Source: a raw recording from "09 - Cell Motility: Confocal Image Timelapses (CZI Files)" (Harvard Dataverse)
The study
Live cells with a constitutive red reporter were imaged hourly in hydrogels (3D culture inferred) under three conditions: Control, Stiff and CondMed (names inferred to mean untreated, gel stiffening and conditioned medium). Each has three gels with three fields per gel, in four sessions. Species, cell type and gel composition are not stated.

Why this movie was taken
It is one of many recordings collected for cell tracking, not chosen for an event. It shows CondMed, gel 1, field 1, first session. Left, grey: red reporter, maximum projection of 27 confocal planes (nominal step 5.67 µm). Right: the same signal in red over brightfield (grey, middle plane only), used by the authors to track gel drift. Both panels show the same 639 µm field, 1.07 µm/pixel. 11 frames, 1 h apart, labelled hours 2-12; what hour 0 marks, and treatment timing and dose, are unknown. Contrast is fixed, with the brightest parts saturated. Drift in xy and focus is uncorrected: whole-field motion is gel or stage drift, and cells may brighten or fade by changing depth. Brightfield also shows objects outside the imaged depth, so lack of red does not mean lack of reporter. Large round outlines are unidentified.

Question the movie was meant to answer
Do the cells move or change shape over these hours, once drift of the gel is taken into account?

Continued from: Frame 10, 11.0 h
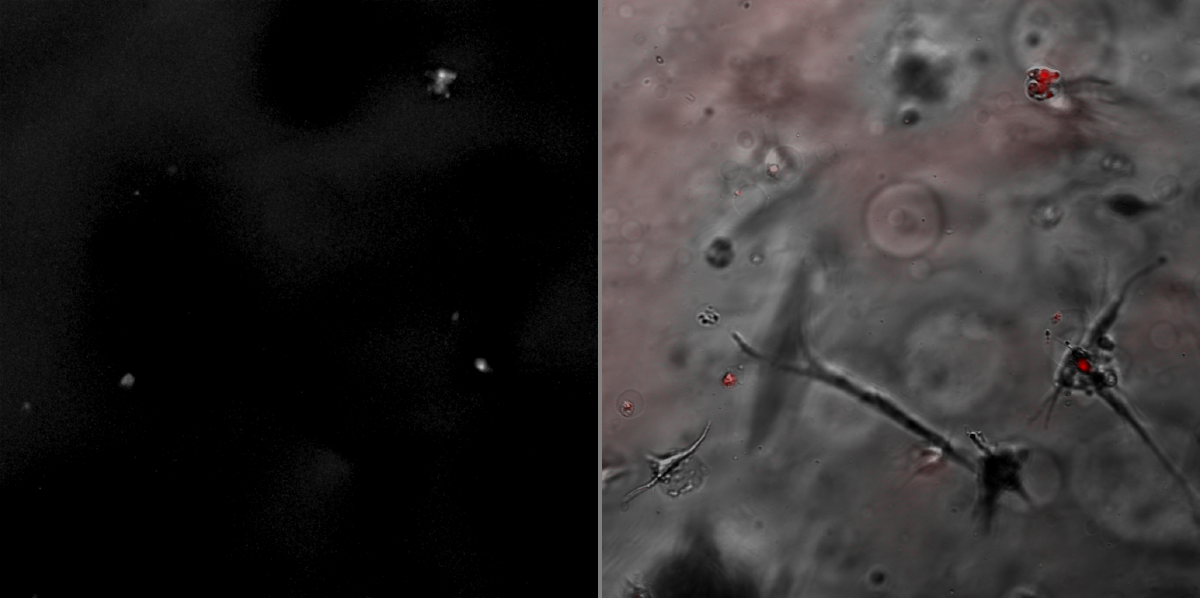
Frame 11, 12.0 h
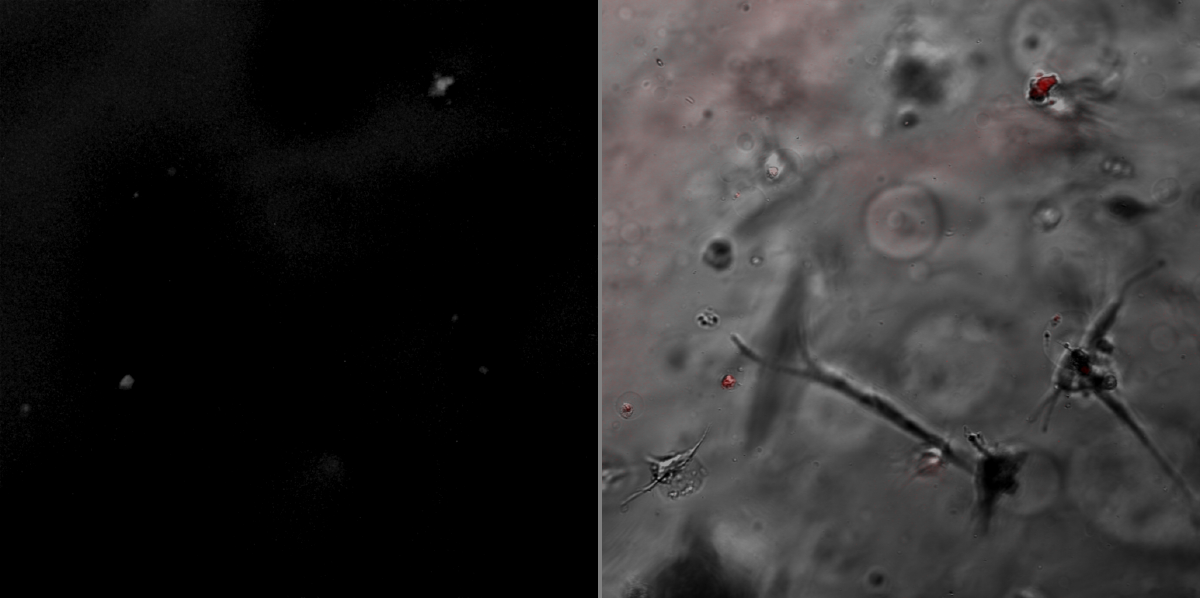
The bright cell loses the spike that crossed the neighbouring round outline. About 20 µm of process present an hour ago is gone in brightfield and a blunt knob remains at its base, while the body and its other processes persist. Withdrawal through actomyosin pulling or loss of the anchor would fit, making this a short-lived protrusion; a change of focus is less likely to erase one process so abruptly, but cannot be excluded.

The rounded cell near the top draws its lobes together. Its reporter dims and changes from the knobbed mass of 11 h to a compact, slanted body, and the round outlines inside it are no longer distinct. Actomyosin could have pulled blebs back in, but shrinkage of a dying cell or a change of focus would look similar. It sends out no clear protrusion, though blurred strands beside it, at another depth, cannot be assigned.

The stellate cell's reporter core nearly disappears, though its dark body and main arms remain, so a depth shift still explains this better than collapse. A small reporter-positive bulb to its upper left sits on the rim of a round outline, so it need not belong to this cell.

The long process and the spread bodies stay within drift. Across these ten hours, the spread cells show no resolvable migration.

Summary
Cells in a hydrogel, probably in 3D, migrate by extending protrusions, gripping the network, pulling with actomyosin and releasing the rear. From 2 to 12 h the spread cells showed no net travel. The cell brightest at 2 h, its stellate neighbour and the round gel outline moved about 27-31 µm in the same direction, which is drift. Their main arms persisted, as anchorage without rear release would predict, though death or confinement would also keep them still. The ends were less static: the long process drew in its tip by about 15 µm, mostly at 3-7 h, and the same cell put out a spike of about 25 µm at 8-9 h that was gone by 12 h. Reporter faded from the long shaft by 7 h, from the brightest cell by 9-10 h and almost from the stellate core by 12 h, while a few small rounded cells gained signal, so depth shift contributes strongly. The rounded cell near the top stayed close to drift overall but changed shape: crescent at 7-9 h, twice notched at 10 h, lobed at 11 h, compact at 12 h.

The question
The movie answers partly. Migration is answered fairly well in xy: comparing 2, 7 and 12 h, the spread cells and the rounded cell follow the gel outline to within several µm. Movement in depth is not measured, and brief excursions between hourly frames would be missed. Shape change does occur, at least locally. The tip withdrawal is the best supported, because the tip approaches a bump on its own shaft and the reporter end recedes at 5-7 h as well. The transient spike and the rounded cell's reshaping (strongest at 10-12 h) are probable, with rotation and focus contributing. Changes in the stellate cell's fine ribs and side processes cannot be separated from depth shift. One field says nothing about an effect of conditioned medium.

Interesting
1. The fading is probably mainly depth. Reporter-positive area fell by about 95% here but by no more than about 25% in four other 2-12 h fields (two CondMed, one Control, one Stiff), which argues against general bleaching. Brightfield focus moved from the bright cell to the spindle cell, and a compact speck vanished within about three hours after holding steady. Yet some processes sharp in brightfield carry almost no reporter, so leakage from dying cells is not excluded. Confidence in depth is moderate to high. Test with a viability dye, a second stable label and deeper stacks.

2. The long process withdraws and then stops. Beyond the bump it shortened from about 40 µm at 2 h to 24 µm at 7 h, roughly 3 µm/h, then barely changed, leaving a fine thread toward the granular cluster. This could be weak-anchor release under tension with a retraction fibre left behind [PMC11081009]. Confidence in withdrawal is moderate, in mechanism low. Test with membrane-labelled stacks, gel beads and myosin inhibition.

3. The rounded cell's lobes and inner outlines could reflect blebbing, vacuoles or early death. Confidence in reshaping is moderate, in mechanism low. Test with minute-scale imaging, annexin V and an actin marker.

